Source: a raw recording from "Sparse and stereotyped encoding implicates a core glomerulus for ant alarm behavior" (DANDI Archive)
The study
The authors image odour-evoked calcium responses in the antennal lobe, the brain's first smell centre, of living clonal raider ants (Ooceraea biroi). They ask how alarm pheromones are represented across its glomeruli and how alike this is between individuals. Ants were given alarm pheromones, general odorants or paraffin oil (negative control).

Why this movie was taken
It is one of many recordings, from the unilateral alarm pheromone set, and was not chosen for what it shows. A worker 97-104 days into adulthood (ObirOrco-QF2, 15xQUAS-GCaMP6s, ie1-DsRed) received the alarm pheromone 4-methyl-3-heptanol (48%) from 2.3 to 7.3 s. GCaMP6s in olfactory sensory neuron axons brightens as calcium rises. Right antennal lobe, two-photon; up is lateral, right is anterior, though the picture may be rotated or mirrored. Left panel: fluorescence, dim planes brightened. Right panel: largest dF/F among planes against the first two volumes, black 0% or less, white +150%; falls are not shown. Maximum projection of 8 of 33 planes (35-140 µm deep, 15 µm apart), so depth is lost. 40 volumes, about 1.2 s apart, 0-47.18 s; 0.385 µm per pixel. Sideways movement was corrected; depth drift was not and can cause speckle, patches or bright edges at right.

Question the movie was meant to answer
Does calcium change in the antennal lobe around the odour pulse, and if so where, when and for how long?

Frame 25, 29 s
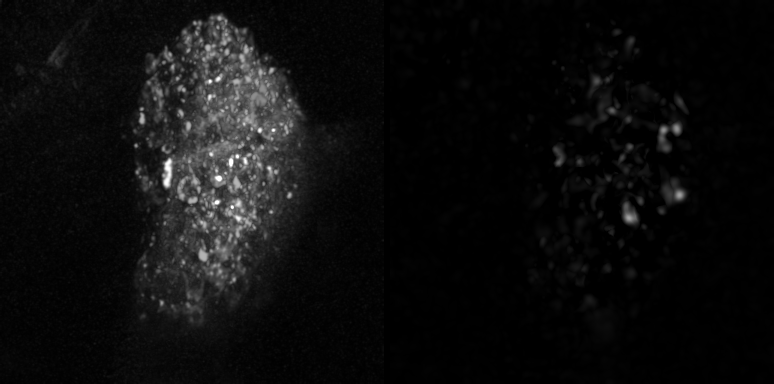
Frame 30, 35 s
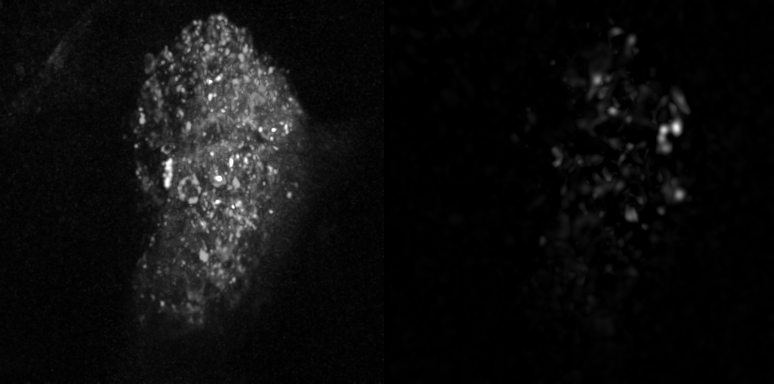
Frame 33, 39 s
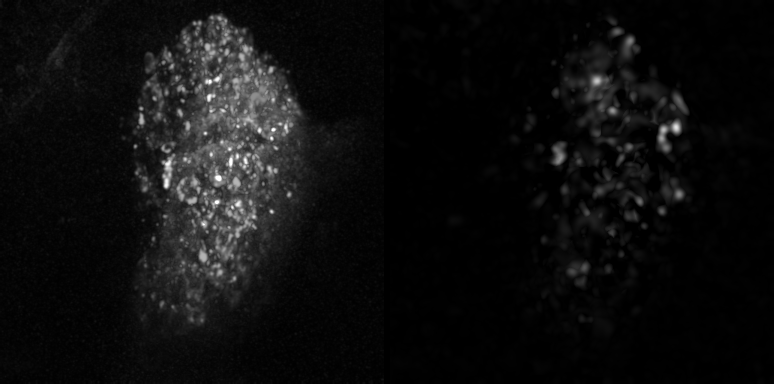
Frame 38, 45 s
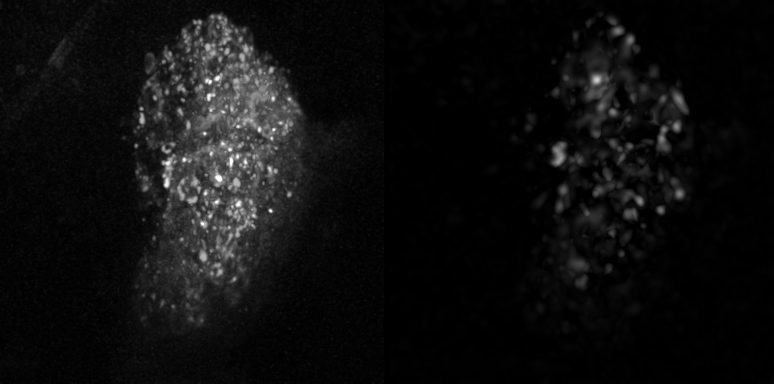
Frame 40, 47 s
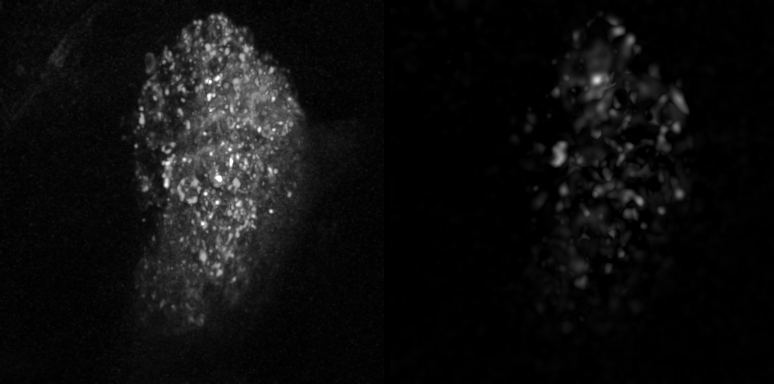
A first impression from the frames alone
Abrupt late event: a beaded terminal group switches on at 29 s, plateaus about 10 s, then fades. Seen: the group is at most a faint smudge at 28 s, is clear one volume later at 29 s, is among the strongest signals from 31 to 39 s, then dims after 40 s with its shape kept. Its puncta also brighten in the raw panel. The neighbouring streak stays bright while the group fades. Inference: a local bout of spontaneous firing in a few sensory axons, release from inhibition, or a delayed offset response. Onset is about 21 s after the pulse, so direct odour drive is unlikely. According to the notes it does not recur in other recordings of this ant. A local shift bringing bright swellings into a displayed plane remains the main rival.

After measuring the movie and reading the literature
Late calcium bout in an ant's smell axons
In one recording of one ant, five tiny beads in the smell centre abruptly doubled in brightness about 21 seconds after a puff of alarm pheromone ended and then partly faded, probably a bout of calcium in a few smell axons, though tissue moving in depth is not excluded.

What could not be tested comes first. The claim of a calcium event needs traces in all 33 planes, a calcium-insensitive label, and paraffin oil trials; none was available. It rests on one event, in 1 of 6 movies and 1 of 3 movies of this ant.

The ant smelled 4-methyl-3-heptanol from 2.3 to 7.3 s and its odour-responsive glomeruli brightened at frames 8-10. Much later, five puncta spanning about 11 x 8 um near the lobe's edge, flat until frame 23, rose 21% at frame 24 (28 s), 72% at frame 25 and 116% at frame 31, and stood at 56% at the end. All five rose together in the raw panel. The first reader's observation is right, except that onset is one volume earlier and the fade is incomplete.

Could the projection have produced it? In part, yes: the movie shows the maximum of 8 planes 15 um apart, so beads moving in from a hidden plane would look like brightening. For calcium: the tissue between beads stays flat, dimming within 20 um is ordinary while brightening is exceptional, the same five-bead layout at 3,000 other positions never steps by more than 15 grey levels against 77, and drift components fitted before the event miss the onset. Against: fitted to all frames, such components account for 85-89% of the trace, leaving less than half the onset step; the beads were not resolved beforehand; a spot 13 um away drops at frame 24, although it fluctuates; the lobe makes a small excursion at frame 26; and isolated late steps are common in all six movies. I put a calcium rise unrelated to the pulse at about 70% and depth shift at about 22%. The duration is less secure than the onset, because the fade overlaps drift.

The cause is inference. The same ant's other alcohol trial and its ketone trial show nothing here (best 6-7%, against 72%), so a reliable delayed odour response is unlikely. Spontaneous firing in a few axons is the simplest reading; damage cannot be excluded.

The record describes odour-evoked responses only, and the source paper could not be opened. The nearest result opened is spontaneous activity in pupal sensory neurons of this ant (abstract). What is left as new is a single unreplicated adult instance. The 33-plane raw file would settle it.

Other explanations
1. Local depth shift bringing bright swellings into a displayed plane, about 22%. For: points (a) to (d) in the observation details; planes are 15 um apart, so a matching loss in a hidden plane would not be seen; another ant shows a late streak with a matching loss beside it. Against: no excess dimming within 20 um, flat tissue between the beads, no other five-bead site steps; the group stays on when the depth excursion at frame 26 reverses.
2. Delayed or rebound odour response, about 5%. For: it follows the pulse. Against: 0 of 1 other trial with the same alcohol and 0 of 1 ketone trial in this ant; about 21 s after pulse end. Two trials cannot exclude an occasional one.
3. Calcium rise from laser or dissection damage, about 2%; no test available. Against: partial recovery within the clip.
4. The ketone-responsive patch: unlikely; it lies about 5-6 um away after registration, and its probable counterpart at (146,262) already rises at frames 8-9 in the main movie.
5. Splice, saturation, bleaching or display artefact, about 1%.

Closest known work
Nearest opened: PMC13733831 (abstract only available), spontaneous calcium transients in sensory neurons of clonal raider ant pupae expressing GCaMP6s. Same: species, cell class, indicator, events without odour. Differs: developing pupae. Left as new: one late event in a worker about 100 days into adulthood, in five axon beads.
PMC11265976 (opened, passages): same preparation in adults; passages read report no such event.
PMC8270923 (opened, passages): Xenopus sensory axons in a glomerulus scarcely show distinct spontaneous calcium events; different animal, opposite outcome.
PMC13066794 (opened, passages): persistent OFF activity in locust antennal lobe projection neurons and mouse bulb; begins at offset, not about 21 s later, and not in sensory axons.
PMC5102459 (abstract in search only, not opened): Orco controls spontaneous activity of moth receptor neurons.

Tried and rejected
Whole-lobe drift as the full cause: does not explain the onset when fitted before the event, but explains 85-89% of the trace when fitted to all frames, so rejected for the onset only. Compensating loss within 20 um: none beyond the movie's usual level, apart from one fluctuating spot 13 um away. Chance alignment: 0 of 3,000 placements reach the group's step. Ketone-responsive patch: 5-6 um away. Repeat in this ant: 0 of 2. Beads visible beforehand: not found. My earlier statement that no neighbour falls in step was too strong and is withdrawn. Searches found no adult ant case. PMC6107282 gave no match.

